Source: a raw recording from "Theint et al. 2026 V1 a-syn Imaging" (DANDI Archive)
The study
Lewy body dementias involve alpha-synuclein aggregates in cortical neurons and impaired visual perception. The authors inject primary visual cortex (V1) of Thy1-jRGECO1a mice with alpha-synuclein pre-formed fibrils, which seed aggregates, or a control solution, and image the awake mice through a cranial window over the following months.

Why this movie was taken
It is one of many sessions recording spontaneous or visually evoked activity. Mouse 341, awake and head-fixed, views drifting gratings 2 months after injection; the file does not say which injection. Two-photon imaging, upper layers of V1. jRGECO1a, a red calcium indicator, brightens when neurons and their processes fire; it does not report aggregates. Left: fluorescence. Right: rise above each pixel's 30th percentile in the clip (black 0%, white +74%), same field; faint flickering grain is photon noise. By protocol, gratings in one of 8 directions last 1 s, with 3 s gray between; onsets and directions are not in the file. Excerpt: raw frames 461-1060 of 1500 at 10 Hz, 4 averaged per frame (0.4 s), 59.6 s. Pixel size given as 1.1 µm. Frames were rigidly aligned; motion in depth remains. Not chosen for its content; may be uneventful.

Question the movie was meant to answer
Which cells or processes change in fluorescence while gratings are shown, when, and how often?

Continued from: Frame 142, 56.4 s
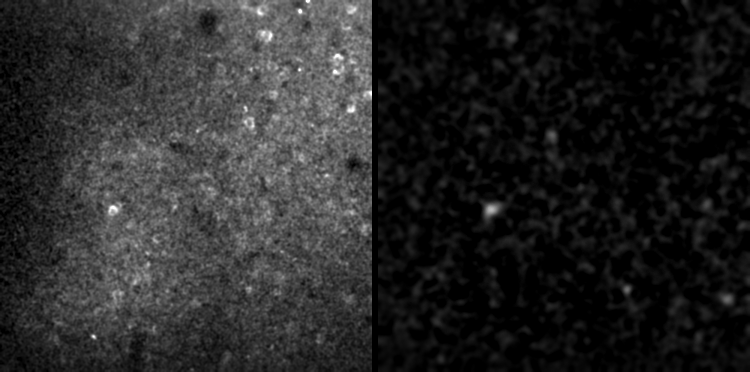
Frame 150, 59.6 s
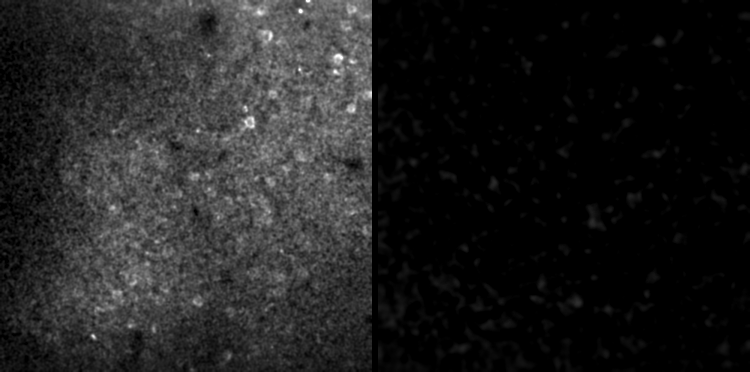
A few V1 neurons fire, the last shared rise arrives on the 4 s beat, and then calcium signal drops across the patch. The soma that burst at 56.0 s weakens in place by 56.8 s with its ring still visible, as clearance would predict. It rises again at 58.0 s, this time with the haze. The two rises are 2 s apart, so both cannot be grating-onset responses; the second may be one, and the first probably is not.

Several strongly labelled cells rise together at 56.8 s, peak at 57.2 s and mostly subside by 57.6 s, just before the haze comes up. These cells can therefore change, and shared input is possible, though a depth shift confined to that moment could contribute. Neuropil brightens at 57.6 s by about 12%, most in midfield, as visual drive to many processes would do. At 58.0 s a midfield soma, the one that fired at 40.0 s, lights up along with a long thin process, probably its dendrite, as when spikes propagate back into the dendritic tree. The process is lost by 58.4 s while the soma lingers, as thin dendrites that clear calcium faster would.

By 58.8 s almost nothing is raised, through 59.6 s. Faint resting rings remain visible and focus is unchanged, so the response has ended.

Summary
Upper-layer V1 neurons, mostly pyramidal, signal spiking when calcium enters, binds jRGECO1a and is then extruded. In this patch a haze of dendrites and axons brightens on a strict 4 s rhythm, from 1.6 s to 57.6 s without a missed beat, by 4 to 17% and usually for 0.4 to 1.6 s. That is the grating cycle. The strongest rises, at 25.6, 29.6 and 33.6 s, recruit a dozen or more somata each; those at 17.6, 21.6 and 53.6 s are weak. Between them a few somata fire at different times, with clean transients at about 4.8, 11.2, 16.8, 28.8, 40.0, 46.8, 51.6 and 56.0 s.

Visual drive is the best cause of the haze. Three other mice viewing gratings show the same rhythm, and two black-screen sessions of this mouse do not. Screen light would brighten the field evenly, whereas midfield rises about three times as much as the dim margin. Depth motion is not the main cause, because strongly labelled cells keep their outlines; movement may add to the busy stretch from 30 to 34 s. Losses within 0.4 s do not imply motion either, since somatic jRGECO1a signal halves in 0.11 to 0.18 s in other Thy1 mice [PMC6181368]. Nothing here reports aggregates or the injection.

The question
Largely yes. Neuropil, many somata and a few processes change. Roughly 170 sites rise at least once, a number that depends on the threshold. About 51% of raised-soma detections fall in the 1.2 s after a haze rise begins, which is 30% of the time, so grating-linked firing is common but not the whole story. Exact onsets are unknown, as is whether a cell answers grating onset or offset. Recurrence varies: the mid-height neuron near the dim margin rises at least seven times (including 11.2, 13.2, 29.6, 44, 56.0 and 58.0 s), and a site low in the field at 13.2, 20.4 and 32.8 s. The same cells tend to return every 32 s, so direction preference can be inferred in relative terms, but the directions themselves are not in the file.

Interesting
1. Response patterns repeat. The set of active cells at one haze rise resembles the set 8 rises (32 s) later, and more weakly 4 rises (16 s) later. One cell near the field edge rises at about 6, 22, 38 and 54 s. This would follow if 8 directions are shown in a fixed order, with opposite directions 16 s apart and cells tuned to orientation. The 32 s repeat also appears in three other grating sessions and not in two black-screen ones. My confidence is high for the 32 s repeat, moderate for 16 s. The stimulus log would settle it.

2. About half of the somatic detections lie outside the haze rises, and one neuron twice rises 2 s apart (11.2 and 13.2 s; 56.0 and 58.0 s), with the later rise of each pair reaching into a haze rise. The earlier ones could be spontaneous, delayed or arousal-linked. My confidence is moderate. Running and pupil records aligned to all 1500 frames would test it.

3. Some of the brightest compact spots barely rise throughout. Lysosomal indicator is likely, since jRGECO1a accumulates there in these mouse lines [PMC6181368] and bright puncta respond less than their somata [PMC4846379]; lipofuscin or debris is possible. My confidence is moderate. Lysosomal staining of the same tissue would separate these.

